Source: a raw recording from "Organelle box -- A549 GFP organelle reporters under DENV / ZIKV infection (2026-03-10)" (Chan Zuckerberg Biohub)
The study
Live A549 human lung adenocarcinoma cells, each well carrying one GFP-tagged organelle marker, were imaged in 3D every 6 h on a spinning-disk confocal in two uninfected wells, one Dengue-infected well and one Zika-infected well, to collect organelle and label-free images under each condition.

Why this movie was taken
It is one field of uninfected control well B2, one of 31 uninfected fields (wells A2 and B2) with this marker; 16 Dengue and 16 Zika fields share its layout, scale and fixed contrast. Left panel: GFP-tagged H2BC21, marking chromatin, as a maximum projection that may not span the cells' whole depth (gamma 0.7; brightest parts can saturate). Right panel: label-free phase of the same field, one plane, reconstructed from brightfield. Scale 0.353 µm per pixel. There are only 4 frames, at 0, 6, 12 and 18 h after the first frame, so cells can move, divide or detach unseen between them. No virus was added here; in infected wells filming began a few hours after virus addition, dose not given. Bleaching, drift and focus were not corrected. The field was not chosen for what it shows and may be uneventful.

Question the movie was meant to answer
In uninfected cells, what do the number, position, shape and chromatin pattern of the nuclei, and the cells in phase, look like at each time point, and does anything change over 18 h?

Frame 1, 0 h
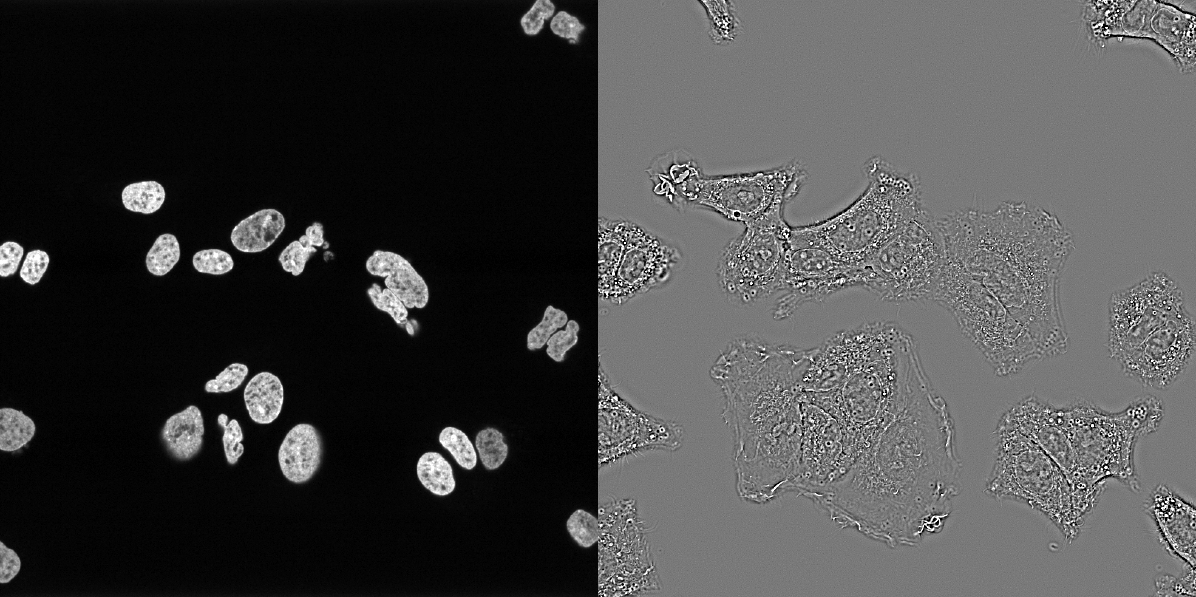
These A549 cells are adherent lung epithelial tumour cells that spread on the substrate and grow in islands. GFP-tagged H2BC21 is a core histone H2B built into nucleosomes, so its signal maps chromatin packing. It can report division as condensed chromosomes, death as shrunken bright fragments, or the chromatin rearrangement that viruses may cause. With no virus added, this field supplies the baseline for the Dengue and Zika wells.

The population is sparse and all the chromatin looks interphase: about two dozen nuclei or large lobes, with no metaphase plates or separating chromosome sets. Most are smooth ovals with denser foci, a thin rim of peripheral chromatin, and dark holes, the larger of which are probably nucleoli. Several cells instead carry lobed or budded nuclei, one with small, dimmer micronucleus-like bodies beside it. The main lobes keep the texture and brightness of their neighbours, and the phase shows flat, spread cells there, which argues against apoptosis. Past chromosome missegregation, failed cytokinesis or envelope defects are likelier, though unseen. Two lobed nuclei within one apparent cell outline toward the right edge fit binucleation, whereas a thin line running between the two lobed nuclei of the broad sheet beside the upper island, and on past them, is probably a border between two cells.

Granular cytoplasm, broad lamellae and pointed protrusions indicate attached, probably motile cells. Folded, curling membrane at the tip of the upper island and at the rim of the large lower island carries no chromatin and is probably ruffling, the upward folding of a protruding edge. Abnormal nuclear shape therefore exists here without infection.

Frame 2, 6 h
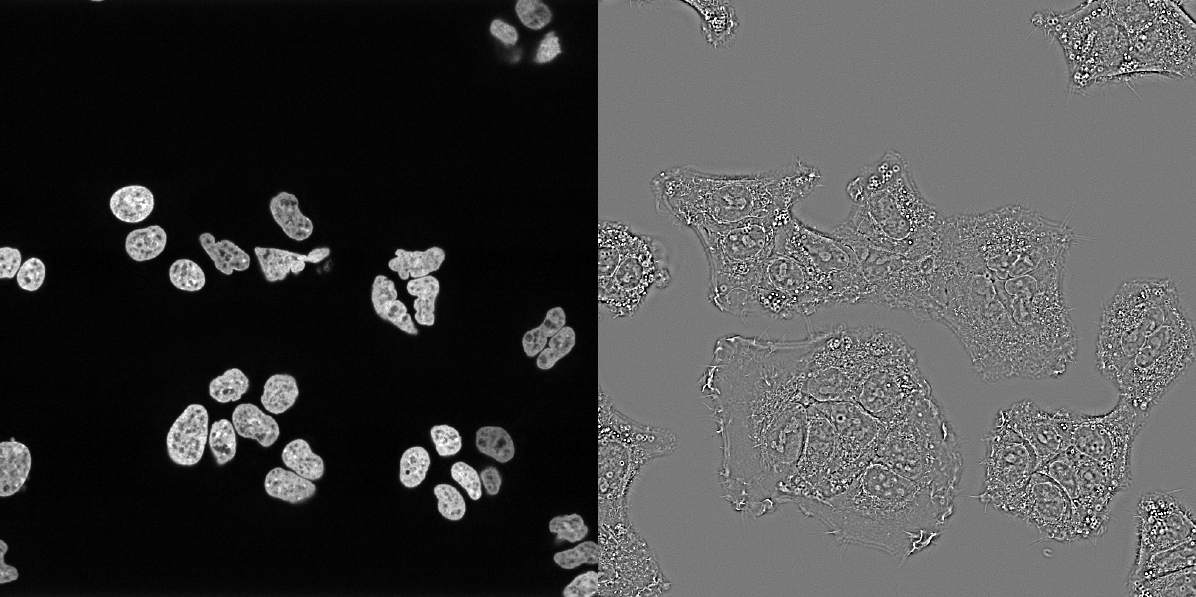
The uninfected population is proliferating: nuclei rise from about 24 to 34, although no mitotic chromosomes are caught, so the divisions fell between frames. In the compact lower-right island, three nuclei become six, mostly smaller, with new cell borders in phase; the dimmest apparently gave an unequal, equally dim pair of about 140 and 60 µm². The large lower island goes from five to seven, its two big ovals probably replaced by smaller pairs. In the upper island, the large dim nucleus is probably the parent of two dim ones now flanking the budded nucleus. Away from the field edges nuclei go from about 17 to 24, against some 3 extra expected if A549 doubles in 23.6 h (PMC7781920). That excess hints at partial synchrony, perhaps among sister cells in the compact island, but numbers this small could also reach it by chance. The remaining rise is at the edges, where entry and division cannot be separated.

Abnormal nuclei persist. The budded nucleus is now angular, with a tethered lobe, in an attached cell, further against apoptosis. Its faint detached fragments lie in a small, rounded, dark-centred body in phase, so an engulfed remnant is possible as well as a micronucleus. The broad sheet beside it now holds three lobed nuclei. A thin line still separates one from the other two, so the rise is probably one nucleus dividing, or its lobes separating, on one side of a cell border. The right-edge pair remains paired, supporting binucleation.

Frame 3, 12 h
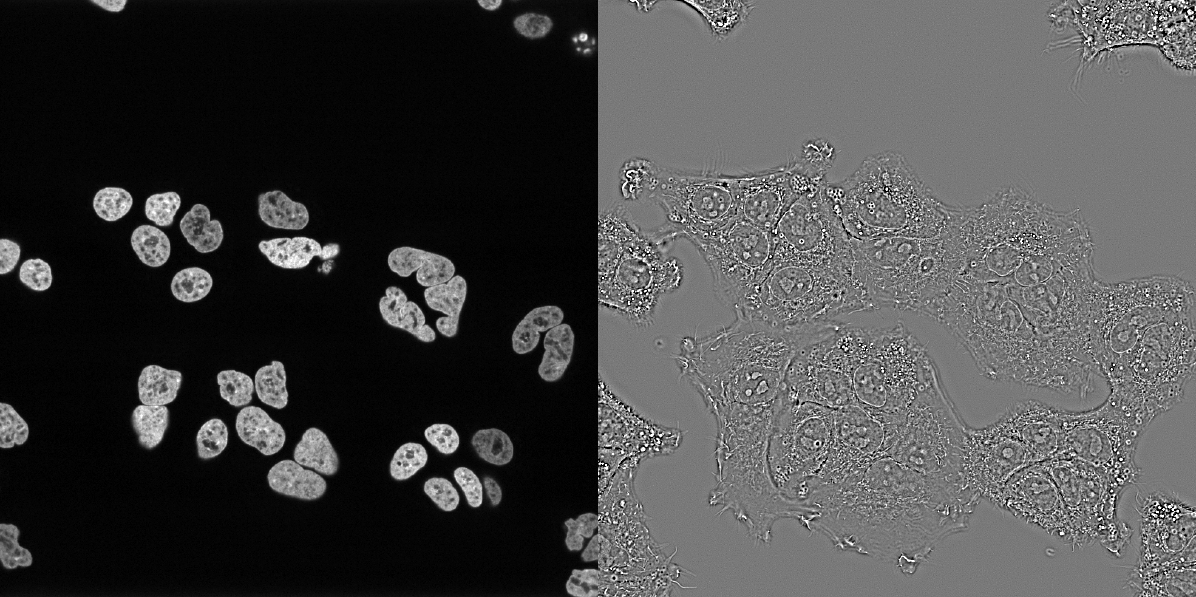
Proliferation continues more slowly: intact nuclei rise from 34 to about 36, with no mitotic chromosomes caught. Two divisions probably explain this. The large round nucleus at the tip of the upper island gives way to two smaller ones, and the big oval in the lower island to a pair in its formerly nucleus-free lamella. The compact island keeps its six nuclei, as expected if those recent daughters are still in interphase.

One cell now appears to be dying. At the top-right edge, a nucleus seems replaced by a tight cluster of small, very bright chromatin bodies inside a rounded, granular cell, suggesting apoptotic fragmentation, although the parent's fate went unseen. Cell death therefore also occurs without virus.

Spreading and migration have joined islands, including the binucleate cell to the broad sheet with three lobed nuclei. These nuclei and the budded one persist; the chromatin body beside the budded nucleus is brighter and still sits in the dark-centred body. The lobed nucleus in the upper island is now cleft and dimmer, but it has widened from about 165 to 195 µm² with nearly the same total signal, and its neighbours dim similarly. That fits flattening as cells spread, perhaps with some bleaching, rather than loss of its chromatin, so nuclear outlines are not fixed.

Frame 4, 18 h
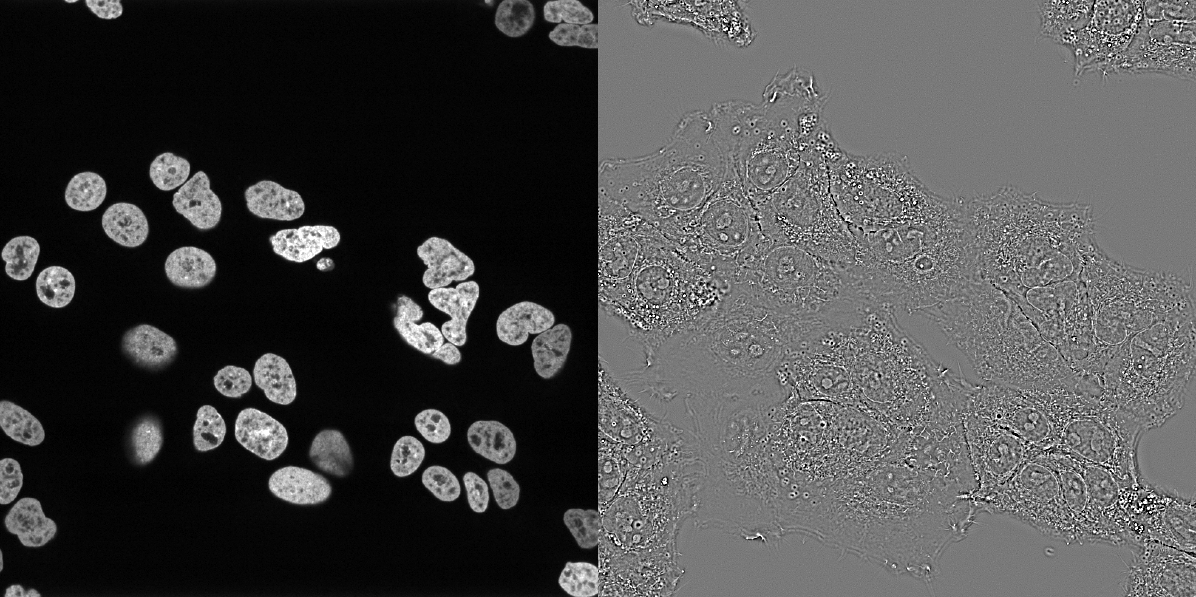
Proliferation has paused inside the islands: each interior nucleus has a plausible single counterpart, about 26 in both frames. The small rise, from about 36 to 39, comes at the field edges, where entry and division cannot be separated. Daughters born in the first 6 h would still be too young to divide again in a cycle of about a day, so the pause agrees with, but does not prove, an early partly synchronous burst.

The cells mainly spread and migrate. Thin lamellae bridge the upper and lower islands, and two touching nuclei at the lower island's left side move from about 14 to 33 µm apart. Nuclei in the spreading upper island widen by about 20 to 50%, most of the compact island's bright nuclei by less than 20%, which suggests flattening with spreading. Several nuclei at the lower island's edges blur, probably lying outside the projected depth rather than losing chromatin.

The dim daughters change most. The dim pairs in the upper and compact islands both become about 30 to 45% brighter as they widen, while the compact island's bright nuclei fade slightly. Histone added during DNA replication, higher reporter expression or a change in depth could each explain this. The compact pair is also closer in size, so its earlier inequality was probably due partly to orientation or imaging depth.

Abnormal nuclei remain in attached cells and change shape. The budded nucleus has its bud against the main body and one compact, bright chromatin body beside it, while the cleft nucleus is now pear-shaped. A clear border separates one of the three lobed nuclei from the two touching ones. The fragmented nucleus is gone, probably cleared, detached or out of view.

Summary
A549 cells adhere, spread, migrate and divide, and H2BC21 in their nucleosomes reports how chromatin is packed through that cycle. At 0 h, about two dozen nuclei or large lobes, all in interphase, lie in sparse islands. By 6 h there are about 34. The compact island has gone from three nuclei to six, so its cells probably all divided between frames. Growth then slows: about 36 nuclei at 12 h, with two probable divisions, and about 39 at 18 h, when the rise is confined to the field edges and division cannot be told from entry. Away from the edges the counts are about 17, 24, 26 and 26. No mitotic chromosomes are caught, as can happen with a brief mitosis sampled every 6 h; other uninfected fields do catch them. Meanwhile cells ruffle and extend lamellae, and the islands merge by 12 to 18 h. Lobed and budded nuclei, and one apparently binucleate cell, persist in attached cells. One cluster of small, bright chromatin bodies at 12 h suggests apoptosis and is gone at 18 h.

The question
The movie answers this partly. All four frames clearly show the baseline: mostly smooth oval nuclei with dense foci and dark, probably nucleolar holes, plus a minority of misshapen nuclei, in flat, granular cells. Over 18 h, nuclear number rises, mostly between 0 and 6 h, and islands spread and join (12 and 18 h). Interphase chromatin shows no field-wide change in pattern; the blurring of a few nuclei at 18 h probably reflects depth. Nuclei in the spreading islands are wider at 18 h, two dim pairs brighten, and individual nuclei change outline. The widening is not general: in two other uninfected fields nuclei did not enlarge. Divisions, parentage and the apparent death are inferred across 6 h gaps, and edge traffic affects the counts. One field cannot say how frequent abnormal nuclei are, or whether infection alters them.

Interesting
1. The compact island's three nuclei apparently all divide by 6 h, then its six stay six through 18 h. Its cells may be sisters sharing cycle phase. Confidence is moderate for the divisions and low for kinship and for any wider synchrony. FUCCI imaging every 10 minutes with lineage tracking would test it.

2. The broad right-hand sheet shows two lobed nuclei at 0 h and three from 6 h. A line between nuclei at 0 and 6 h, clearest at 18 h, suggests that it is at least two cells, with one nucleus on one side and two touching ones on the other. Those two could come from a division, failed cytokinesis or lobe separation. Confidence is moderate for the border and low for the cause. A membrane dye and DNA-content measurement would separate these.

3. The budded nucleus repeatedly remodels its bud and sits in an attached cell for 18 h. From 6 h the chromatin body beside it lies in a rounded, dark-centred structure in phase and grows brighter, so it may be a micronucleus or an engulfed remnant. The envelope or lamina may be weak, or chromosomes missegregated. Confidence is high for persistence and low for cause. Lamin, cGAS and lysosome staining, with centromere FISH, would test these. It matters because ruptured micronuclei are reported to trigger innate signalling that might confound virus comparisons (PMC12161462), although another study found them weak activators (PMC10837050).

